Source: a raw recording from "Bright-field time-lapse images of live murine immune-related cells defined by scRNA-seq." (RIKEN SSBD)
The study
The depositors filmed single live mouse cells, then isolated each with an automated cell picker and assigned its type by single-cell RNA sequencing. One set covers three cell lines (T cell, leukemia, hematopoietic progenitor); another covers primary blood CD4+ T, CD8+ T and B cells.

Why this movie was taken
It is one of many recordings in a collection pairing bright-field movies with sequencing-defined cell types, and was not chosen for a particular event. This cell was typed as hematopoietic progenitor line; the lines were imaged as a mixture (inferred from the file name). No treatment, stimulus or control is recorded; medium, temperature and substrate are unknown. Greyscale transmitted light, Nikon Ti2-E, 20x objective, one focal plane: brightness is optical contrast and depends on focus, not a reporter. 30 frames, 1 min apart, 0 to 29 min. Single panel, 32 x 32 µm crop, enlarged 4x to 0.08 µm per pixel with fixed contrast; no frames dropped or averaged. The crop appears re-centred on the cell (inferred), so travel across the dish cannot be read.

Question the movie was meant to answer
No specific question is stated; what do this cell's outline, size and internal texture look like over 29 min, and do they change?

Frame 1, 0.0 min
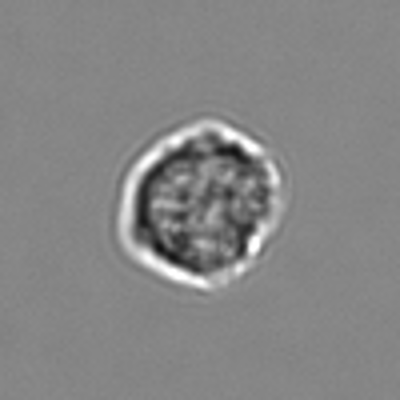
This is a single living mouse hematopoietic progenitor line cell. Blood progenitor lines generally grow in suspension and cycle actively, with a large nucleus, a modest shell of cytoplasm packed with ribosomes, mitochondria and vesicles, and a thin actomyosin cortex under the plasma membrane. Cortical tension tends to round such a cell, while local actin assembly or weakening of the membrane-cortex attachment pushes out ruffles or blebs. With no stimulus recorded, the movie probes spontaneous behaviour over half an hour: whether the cortex remodels, the volume holds and the organelles rearrange.

At the start the cell is compact and probably unpolarized, about 13 µm across including its bright refractive rim, with no long protrusion or uropod. Its cortex is not uniformly tensed, because the outline is faceted, with blunt corners instead of a smooth circle. Along one lower flank the rim is broken into bright spots and a faint patch, possibly small ruffles or blebs, although membrane tilting out of the focal plane could look similar. The interior is densely granular, fitting organelle-rich cytoplasm over and around the nucleus, whose border cannot be traced. An intact edge and no ballooning or shrinkage suggest a viable cell, but one frame cannot prove it. Condensed mitotic chromosomes and a cleavage furrow are not evident.

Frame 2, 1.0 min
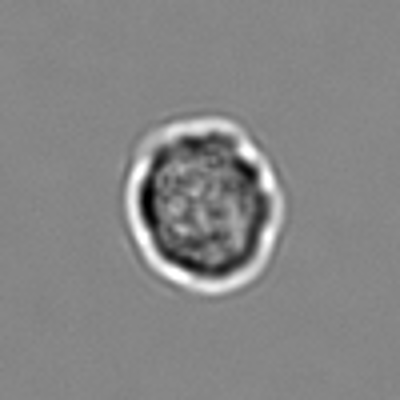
The cell is actively remodelling its surface: within one minute the blunt corners have mostly relaxed into a smoother, slightly elongated oval. The lower flank that was broken into spots now has a continuous, even rim, so the possible ruffles or blebs there have probably been retracted as cortical actin and myosin pulled the membrane taut. Meanwhile the opposite end has a broad, low bulge with a shallow notch at its shoulder, fitting a region where the cortex yields or actin pushes outward. The deformation seems to have shifted around the surface rather than stopped, although a loosely attached cell rolling could bring a different side into view.

The projected outline is about 12.5 by 14 µm, so its area has barely changed and there is no sign of swelling or shrinkage. The granules have a new arrangement and cannot be matched one to one, which fits organelle movement, rotation or a small focus shift.

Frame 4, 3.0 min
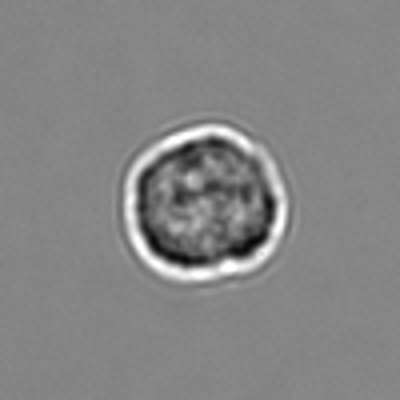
The cell is pulling its bulge back in and rounding up, then denting its surface at new places. By 2 min the broad bulge and its shoulder notch have largely flattened, leaving a continuous rim and an outline about 13 µm across in every direction. The likeliest cause is actin and myosin rebuilding under the yielding membrane and restoring tension. By 3 min the blunt corner opposite the old bulge has flattened beside a small new notch, and a slight kink marks the former bulge side. Such turnover, about a minute per deformation, fits a cortex that fluctuates locally without settling on a front and rear, though rolling remains possible.

The projected area is slightly smaller than at 1 min, as expected if an elongated cell rounds at constant volume, but the difference is near measurement error. A dark irregular band now crosses the interior. It may be a nuclear fold or grouped organelles; a single appearance does not establish a metaphase plate.

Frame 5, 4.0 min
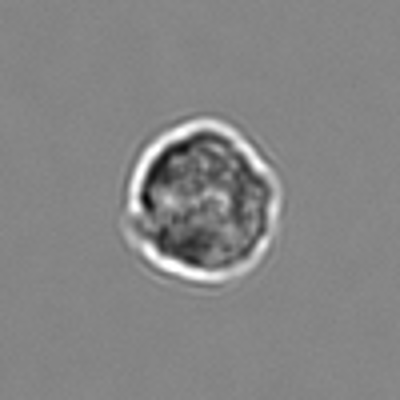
The cell has pushed out a small, shallow protrusion on a flank that was smooth a minute ago. About 2 µm of the bright rim is interrupted there, and a faint, thin-edged bulge stands less than 1 µm beyond the neighbouring outline. The best guess is a small bleb, in which cortical pressure lifts membrane off weakened actin anchorage; in other cells blebs inflate within tens of seconds, so one could form between these frames. A thin actin ruffle, or membrane out of focus, could look similar.

Elsewhere the 3 min notch has smoothed, while the side that was kinked now forms a blunt shoulder, so tension still varies around the surface. Rolling could explain part of this rearrangement.

The projected area is similar or slightly smaller, with no sign of swelling. The dark band across the interior is gone, replaced by scattered granules and patches, which weakens the metaphase-plate reading and favours organelles or nuclear folds seen from a changing angle or focus.

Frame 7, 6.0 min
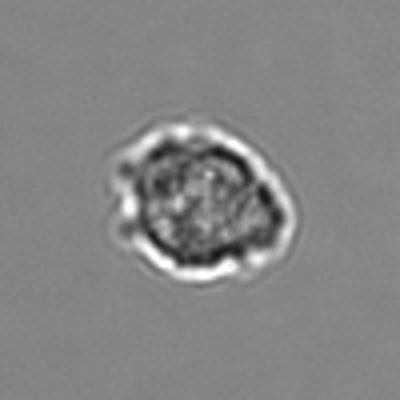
The cell first pulls its surface taut, then deforms in several places at once. By 5 min the small protrusion has gone and the rim is continuous around a nearly round body, about 13 µm across with two blunt corners. Retraction within a minute fits either a bleb recaptured by actin and myosin or a collapsing ruffle; rolling could also hide it.

By 6 min the cell has lengthened to about 15 µm. A broad bulge, with a notch at its base, extends from one end, and two small knobs, each about 1-1.5 µm, interrupt the rim at the opposite end. The knobs are probably blebs or cut-across ruffles, while the bulge suggests cytoplasm pushed into a yielding region of cortex. These opposed ends are the first hint of polarity, but one frame cannot establish a front and rear.

The projected area rises by roughly 8% in that minute, part of it in the thin-edged knobs, so the cell has probably flattened or unfolded membrane as it stretched; one focal plane cannot exclude slight swelling. A dark inner arc sets the bulge apart from the main body and might follow the nucleus, though refraction at the folded surface could produce it.

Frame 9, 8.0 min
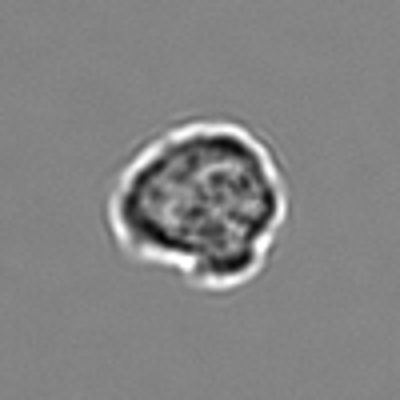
The cell keeps one lobe out while its other protrusions come and go. By 7 min the two knobs are gone, although the notch beside the bulge has barely moved, so retraction explains their loss better than rolling. A faint-edged corner stands near one former knob site, probably another bleb or ruffle. By 8 min that place is smooth, and the nearest corner with an offset edge lies about 3-4 µm further round.

The bulge widens along its flank at 7 min, then becomes a narrower lobe standing about 2 µm out, with a dent on each side. Its notch shifts about 3 µm around the edge in the last minute. If the offset corner is the same one, it has moved the opposite way round, so turning of the whole cell in plane would not explain both. The cortex may be contracting on one side of the lobe while yielding on the other, as in circulating blebs in other cells, although the corner could instead be a new outgrowth on a turned cell. Granular contents reach the lobe's base, suggesting that cytoplasm fills it.

This persistence shows that not every deformation turns over in a minute. The small, one-sided lobe without a visible chromosome plate does not suggest cytokinesis, and projected area is little changed.

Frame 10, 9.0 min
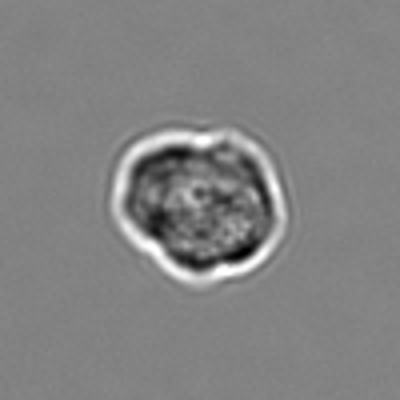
The cell is drawing its lobe back in, and the deformation is also shifting around its edge. The two dents flanking the lobe have moved about 3-4 µm in the same direction while staying a similar distance apart. The lobe between them is now a broad, low swelling, so cortical actin and myosin have probably regained tension there and returned some cytoplasm to the main body.

A new dent indents the opposite side, beside a small blunt corner with a weaker rim. It lies roughly where turning the whole cell by about 30° would carry the earlier slight kink there. This makes in-plane rotation more likely than I allowed at 8 min, although a travelling band of contraction could also move the lobe's dents. Rotation alone does not explain the flattening.

The granules are rearranged and cannot be matched well enough to decide. The outline remains about 14 µm long but is slightly narrower; a lobe retracting or tilting could explain this without volume loss.

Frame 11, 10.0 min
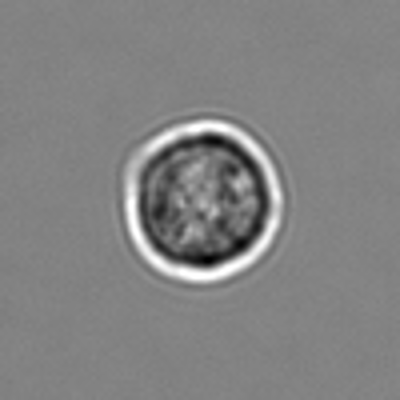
The cell has pulled its whole surface taut and rounded up, ending the lobe episode that began by 6 min. All three dents and the low swelling are gone within a minute, and the outline has gone from about 14 by 12.5 µm to roughly 13 µm in every direction. In-plane rotation cannot erase dents, so whatever turning occurred at 9 min, the cell has now changed shape. Probably actin and myosin have evened out tension around the cortex, returning the lobe's cytoplasm to the body; out-of-plane rolling could hide some dents, but less easily all of them.

Two blunt corners with weaker rim remain on opposite sides, so the cortex is not perfectly uniform. The rim is otherwise brighter and more even, though no thicker, fitting a smoother and perhaps steeper edge; focus may contribute.

Projected area is only about 4% lower, near measurement error. Similar rounding at 2 and 5 min, and granular contents without a chromosome plate, favour recurrent cortical relaxation over mitotic rounding.

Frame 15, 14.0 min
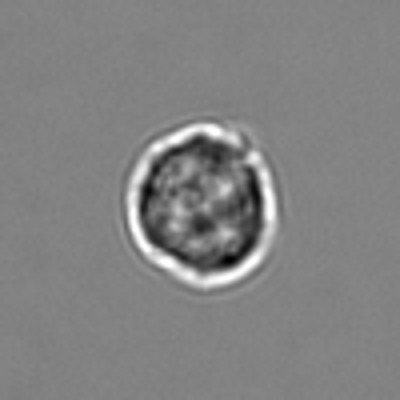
The cell holds its tight, rounded state only briefly, then its cortex starts deforming again. At 11 min one side pushes out smoothly, and a creased line about 3 µm long crosses a granule-poor region behind it. This could be a nuclear fold with the organelles crowded to the other side, but a surface wrinkle would look similar, and it is gone a minute later. By 12 min the cell is nearly round, about 13 µm across, with one weakened stretch of rim.

The cortex then becomes uneven quickly. At 13 min a sharp corner, a flattened flank and a dark patch under the rim appear, the patch perhaps a membrane fold. By 14 min these have rearranged into a faceted outline with a small cleft and a faint outpocketing, probably a new bleb or ruffle.

The rim loses its evenness as the cell becomes angular, while its width hardly changes, so the edge has become folded and unevenly tilted more than uniformly shallower. Projected area at 14 min is roughly 10% below 12 min, too small and focus-dependent a drop to mean volume loss.

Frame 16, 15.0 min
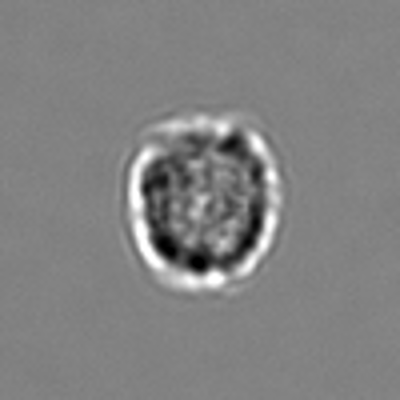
The cell's cortex has become uneven over much of its surface, in the most widespread disturbance of the rim so far. The small outpocketing at 14 min is replaced by a broad, faint-edged cap about 6-7 µm wide over that end, offset from the brighter rim on both sides. Grey, granule-poor material lies beneath it, so membrane has probably lifted off weakened cortex as a wide bleb, with cytoplasm flowing in. A ruffle sheet tilted out of focus could look similar.

The opposite, pointed end has blunted into a fainter rim with a bright knob, and one flank has a small break. With both ends changing, a single stable front is unlikely.

Dark patches, up to about 1.5 µm, now line the inside of the rim. They could be membrane folds or crowded organelles. The finer central texture suggests a focus shift or rolling, which may exaggerate the rim breaks. The outline is about 12 by 14 µm, roughly recovering the area that seemed lost at 14 min and arguing against sustained shrinkage.

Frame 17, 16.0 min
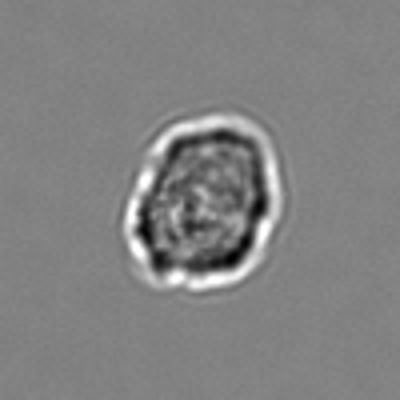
The cell has closed its broad cap back into a continuous surface and lengthened, while the cortex stays uneven elsewhere. The faint, offset edge is now a smooth rim flush with both flanks, so if the cap was a bleb, actin and myosin have probably rebuilt beneath it and pulled the membrane in within a minute; a tilted ruffle returning to focus could look similar.

The outline is now about 15.5 by 12 µm, slightly longer than the lobed cell at 6-7 min. The cell may also have turned in plane. The bright knob at the opposite end and the weak spot on one flank both sit about 2-3 µm further round in the same direction, and the long axis leans the same way, fitting a turn of roughly 20-30°. Beside the knob's new position, a cleft sets off a small, faint-edged corner, perhaps a new bleb, and one flank has flattened with a break in its rim.

The dark patches have merged into a more even band under the rim, which suggests refraction at a steeper edge more than discrete organelle clusters. Projected area is little changed.

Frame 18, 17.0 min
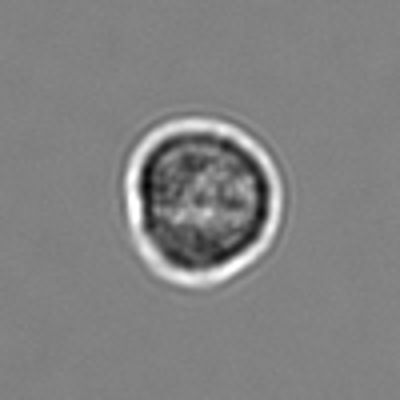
The cell has pulled its surface taut again, ending within a minute the widespread disturbance that peaked at 15 min. The cleft, the bright knob, the faint-edged corner and the flank breaks have all gone, leaving a continuous rim around an outline of roughly 12.5 by 13.5 µm. In-plane turning could move these features but not erase them, so the cortex has probably regained even tension as actin and myosin reattached to the membrane and drew it in. Rolling or a focus shift could hide some of them.

Rounding is incomplete: one end still tapers between two flattened flanks, and a slight kink marks the opposite shoulder. The rim is again unbroken and more even, without becoming thicker, as it was in the earlier rounded states.

The dark band beneath it is now thinner and more uniform, supporting refraction at the edge over organelle clusters. Granules have rearranged without a chromosome plate. Similar rounding at 2, 5, 10 and 12 min points to irregular, reversible cycles, and little-changed projected area gives no sign of swelling or shrinkage.

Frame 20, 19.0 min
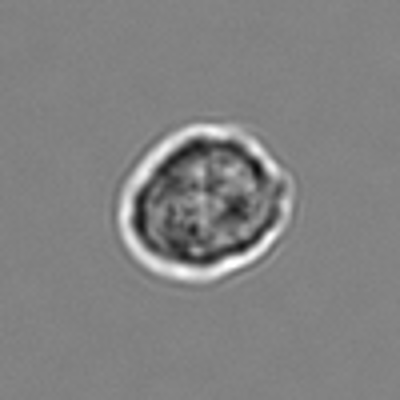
The cell finishes rounding, then its cortex yields again within about a minute. At 18 min the taper has gone and the outline is nearly circular, about 12.5 by 13 µm, but one flank already has a slight dent, a bright bead and a faint blunt corner. By 19 min the cell has lengthened to about 14 µm toward that side. There the rim is interrupted for about 2 µm by a thin-edged bump standing less than 1 µm out, probably a small bleb or ruffle on cortex that was already weakening. A shallow dent below it and flattened flanks suggest uneven contraction, though turning or rolling may have shifted these features.

Paired spots near the opposite edge at 18 min, possibly vesicles, cannot be found at 19 min, when a dark patch nearly 2 µm wide lies behind the bump. Organelle movement or a changed view could explain both. The rim becomes fainter and less even as roundness is lost, and projected area shows no clear change.

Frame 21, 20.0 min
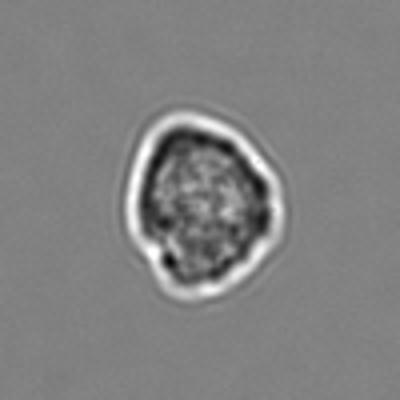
The cell pushes a broader region of its body outward while its small bump disappears from the flank where it stood. Only a blunt, continuous corner remains there, so a bleb may have been recaptured by actin and myosin, or a ruffle may have collapsed. About a quarter of the way round from it, a rounded lobe extends beyond a new notch, with granular contents filling it. Cortex contracting at the notch could be driving cytoplasm into a yielding region beside it, much like the lobe at 6-8 min.

The long axis is about 15 µm, close to the lengths reached at 6-7 and 16 min, and lies nearly perpendicular to its direction a minute ago. In-plane turning is therefore a serious alternative: turning the earlier outline by about 100° matches the new one well and would carry the bump to the lobe's position, making the lobe its enlarged successor. The granules cannot be matched to decide. Turning would not explain the deeper notch or the added length.

The one-sided notch and lack of a chromosome plate argue against cytokinesis. The cell is about 12.5 µm wide and its projected area is roughly 8% larger, as stretching and some flattening could produce without a volume change.

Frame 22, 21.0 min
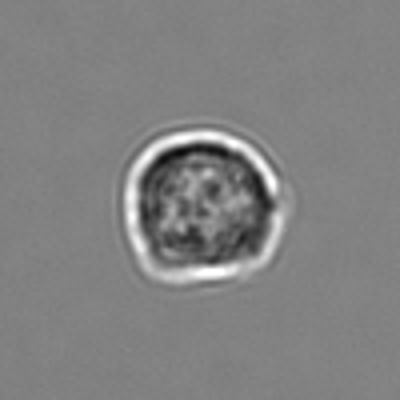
The cell has pulled its lobe back in within a minute, shortening from about 15 µm to a compact body roughly 12.5 µm across. The notch beside the lobe has gone and that end is now a flattened flank about 7 µm wide, so cortical actin and myosin have probably contracted there and returned granular cytoplasm to the main body. Turning alone could not shorten the cell this much, though an elongated cell tipping on end could contribute.

Tension is still uneven. The rim is broken for about 1.5 µm, with a faint edge just beyond it, near the blunt corner where the 19 min bump closed. This may be a new bleb or ruffle at a persistently weak patch of cortex, but rotation makes the match uncertain. A fainter weak spot lies at one end of the flattened flank.

Projected area looks perhaps 10% smaller, which a rounder, taller cell could show without losing volume. Dark patches near the flattened side form no chromosome plate.

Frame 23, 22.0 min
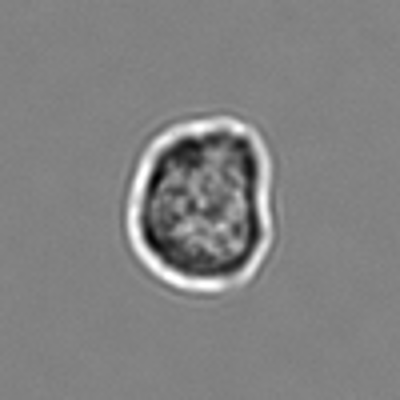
The cell has lengthened again within a minute, to about 14 µm, while narrowing to about 11.5 µm and drawing in one side. The weak rim patch on that side has closed, probably as actin and myosin rebuilt beneath a bleb or a ruffle collapsed. The same flank is now straight to slightly concave, between a blunt corner and a rounded end that has pushed outward. Cortical contraction along this flank could be squeezing cytoplasm toward both ends, since the side that was flattened at 21 min has also filled out.

Turning is a real alternative: a rotation approaching 90° would carry the old flattened flank close to the concave one, and the granules cannot be matched to decide. It would not explain the narrowing.

The end beside the concave flank has an uneven rim with dark patches behind it, perhaps membrane folds or crowded organelles. Projected area is little changed, so the cell has redistributed its contents, and the shallow one-sided dent does not suggest cytokinesis.

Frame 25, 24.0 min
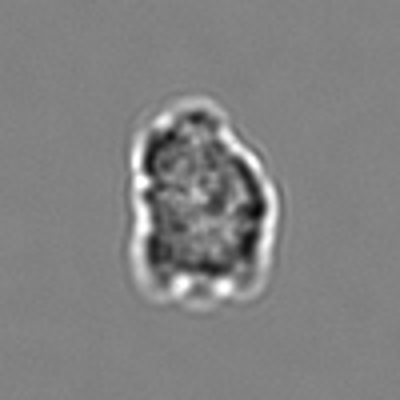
The cell is redistributing its contents along its length and then breaking out in protrusions at both ends, its strongest deformation so far. By 23 min the concave flank has filled out, while a deep notch on the opposite side sets off a broad lobe, probably as cortical contraction there pushes granular cytoplasm toward the more yielding end. By 24 min that notch has shallowed into a beaded, creased flank, and the cell has stretched to about 17 µm with little change in width.

The lobe end now carries a faint-edged cap. The other end has two rounded corners with a small bump between two bright spots, probably the bump's folded neck. A faint sliver lay outside the rim there at 23 min, so this bump has probably grown in place as a bleb, although ruffles could look similar.

Projected area is about 15% larger than at 22 min, mostly gained in the last minute. The gain goes with elongation and a fainter, interrupted rim, so flattening or unfolding is likelier than swelling, but soft edges blur the measurement. Protrusions at both ends give no clear front, and without a lasting furrow or chromosome plate, division is unlikely.

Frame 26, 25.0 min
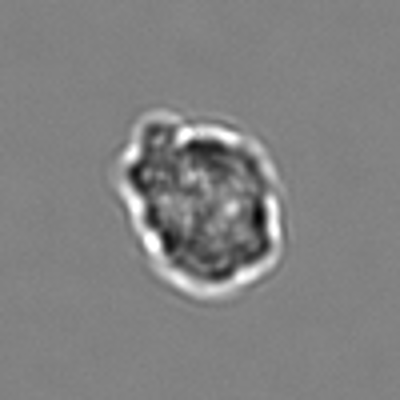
The cell is pulling itself compact again but keeps breaking out at new places. The end that carried two corners, a small bump and its bright neck spots is now one smooth, continuous curve, so cortical actin and myosin have probably recaptured the bump and returned cytoplasm to the body. Overall length has dropped only from about 17 to 16 µm, because a knob about 3 µm wide now stands out at the other end, with granules inside and a sharp notch beside it. This may be the former capped lobe pinched narrower and swung sideways by turning, since the long axis has leaned over by about 20-25° toward the knob, or a new outgrowth.

Next to the knob, a blunt corner has a faint, broken rim. On the opposite flank, about 5 µm of faint edge lies slightly outside the neighbouring bright rim, probably a shallow bleb, though a tilted ruffle could look similar.

Projected area falls by only about 5%, within the uncertainty of these faint edges, so the recovery has begun but most of the spread at 24 min remains.

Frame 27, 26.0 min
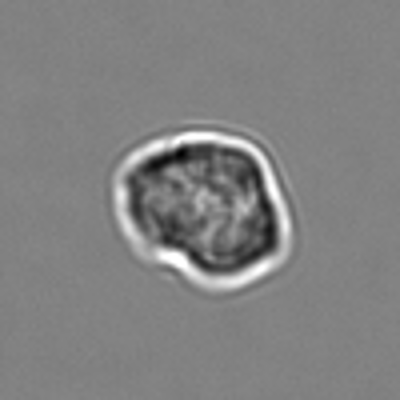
The cell pulls its knob back in and restores a continuous surface within a minute, though it does not become fully round. Cortical actin and myosin have probably returned the knob's granular contents to a broader, smoother lobe at the same end. The broken corner beside the knob and the faint, offset edge on the far flank are also gone, fitting blebs recaptured by rebuilding cortex or ruffles that collapsed.

The cell has probably turned in plane at the same time. Its long axis has swung by about 40°, and turning the earlier outline by 20-40° carries the knob to the new lobe, the notch beside it to a small seam in the rim, and a bright bead on one flank to a new dent. The knob still had to retract, because turning alone would leave it projecting, and contraction may have deepened the fold at the bead into the dent.

The cell is about 15 by 12 µm, with projected area about 5% lower. Its rim is brighter and more even, as expected once thin-edged protrusions are withdrawn. The shallow, one-sided dent and lack of a chromosome plate still argue against division.

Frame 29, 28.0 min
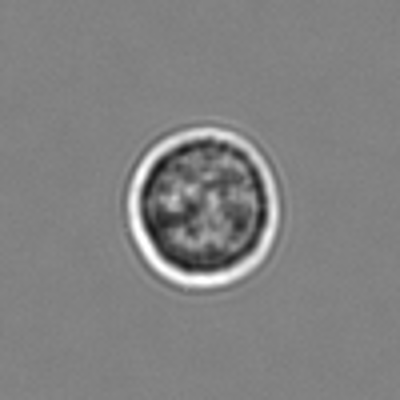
The cell completes its recovery from the strong deformation at 24-25 min, rounding up at least as fully as at any earlier time. By 27 min the dent and the rim seam are gone, leaving a smooth oval of about 14 by 12 µm with one blunt, fainter-rimmed corner. By 28 min that corner has been absorbed into a nearly circular outline, about 12 by 13 µm. Cortical actin and myosin have probably regained even tension all round.

A dark interior patch with brighter granules above it, and a tiny nick inside the rim, keep roughly the same positions from 27 to 28 min. This tentative match suggests the cell turned little in that minute, so the final rounding is mostly real reshaping.

Projected area is about 12% below 26 min and, with 14 min, the smallest so far. A rounder, taller cell at similar volume would look smaller in this way, although height is not measured. The rim is the most even since 17 min without being thicker. The scattered dark patches form no chromosome plate, so this looks like another reversible rounding rather than mitotic entry, though its duration is unknown.

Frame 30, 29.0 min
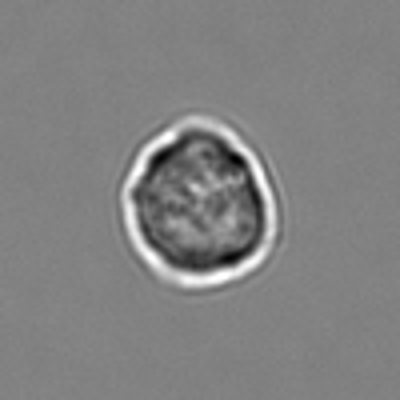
The cell loses its rounded state within a minute, its cortex yielding again at one end. A low, blunt bulge about 4 µm wide now rises there, and the outline has lengthened from about 13 to 14 µm. Its rim is fainter, with an abrupt step on one side, so cortical pressure has probably pushed cytoplasm into a weakened region. A shallow bleb or tilted ruffle could look similar. The bulge lies near the nick seen at 27-28 min, perhaps an early weak spot, but turning makes that match uncertain.

A second blunt corner with weak rim has formed on one flank. Dark patches underlie flattened or slightly dented stretches, fitting local contraction, though edge refraction may create them. The granules no longer match those at 28 min.

Projected area is similar or slightly larger, with no sign of lasting volume change. This quick loss of roundness, without a chromosome plate, argues further against mitotic rounding. The cell ends as it began, intact and faceted, after repeated reversible reshaping without a stable front or rear.

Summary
This hematopoietic progenitor line cell keeps reshaping with no lasting change in projected area. Its outline probably reflects competition between actomyosin tension, which rounds the body, and local cortical weakening or actin assembly, which lets membrane and cytoplasm push outward; neither actin nor myosin is labelled.

The cell begins faceted, smooths by 1-2 min, and raises brief small bumps at 4 and 6 min. A lobe present at 6 min narrows by 8 min, flattens at 9 min and is gone at 10 min, when the cell rounds. The surface becomes uneven from 13 min, with a wide faint-edged cap at 15 min and a 15.5 µm outline at 16 min, then tightens at 17-18 min. Further changes follow: a 15 µm elongation at 20 min, a compact body at 21 min, a concave flank at 22 min, and a stretch to about 17 µm with protrusions at both ends at 24 min. The cell recovers to near-round by 28 min, probably turning in plane as it does so, then bulges again at 29 min. It shows no stable front, lasting furrow or chromosome plate.

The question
The movie answers the question partly. Outline clearly changes, often within a minute: faceted at 0 min, lobed at 8 min, uneven at 16 min, concave on one flank at 22 min and faceted with a blunt bulge at 29 min.

Size shows no lasting trend. The body is usually 12-14 µm across, and projected area stays within about 10% of its mean except at 24 min, when it reaches about 15% above the value at 22 min before falling again. One focal plane cannot measure volume, so flattening and true swelling cannot be fully separated.

The interior stays granular throughout, but its pattern is lost between frames: one frame generally matches the next no better than it matches frames many minutes away. Organelle movement, rotation and focus shifts cannot be separated, and the nucleus cannot be traced, so the texture answer is weak.

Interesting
1. The cell alternates irregularly between near-round states (2, 5, 10, 12, 18 and 28 min) and deformed ones. This could mean cortical contractility fluctuates without a stimulus. Other recorded cells of this line also deform and re-round over minutes, so the behaviour is not peculiar to this one. I am confident in the reshaping, less so in its cause. Imaging labelled myosin and F-actin every few seconds, with and without a ROCK inhibitor or blebbistatin, would test it.

2. Most small bumps vanish within a minute, whereas the 6-9 min lobe persists and its dents shift around the edge. It may be a circulating bleb or a travelling band of contraction; in mouse embryo cells, cortical contraction waves travel round the surface with periods of 80-150 s (PMC8982894), too fast for one frame a minute to follow. In-plane rotation is a serious alternative, here and at 20 and 26 min; confidence is low to moderate. Membrane and nuclear labels, with fast three-dimensional imaging, would separate them.

3. Projected area is generally larger when the cell is stretched and smaller when it is round, peaking at 24 min and lowest at 14 and 28 min. This suggests flattening and membrane unfolding at near-constant volume, as in blebbing cells elsewhere, which maintain their volume (PMC9337749). The rim is brighter and more even in the round states but not thicker, so it gives little independent evidence of height. Confidence is moderate, because focus and faint edges affect the measured area. Volume measurement by fluorescence exclusion, alongside a membrane tension probe, would test it.

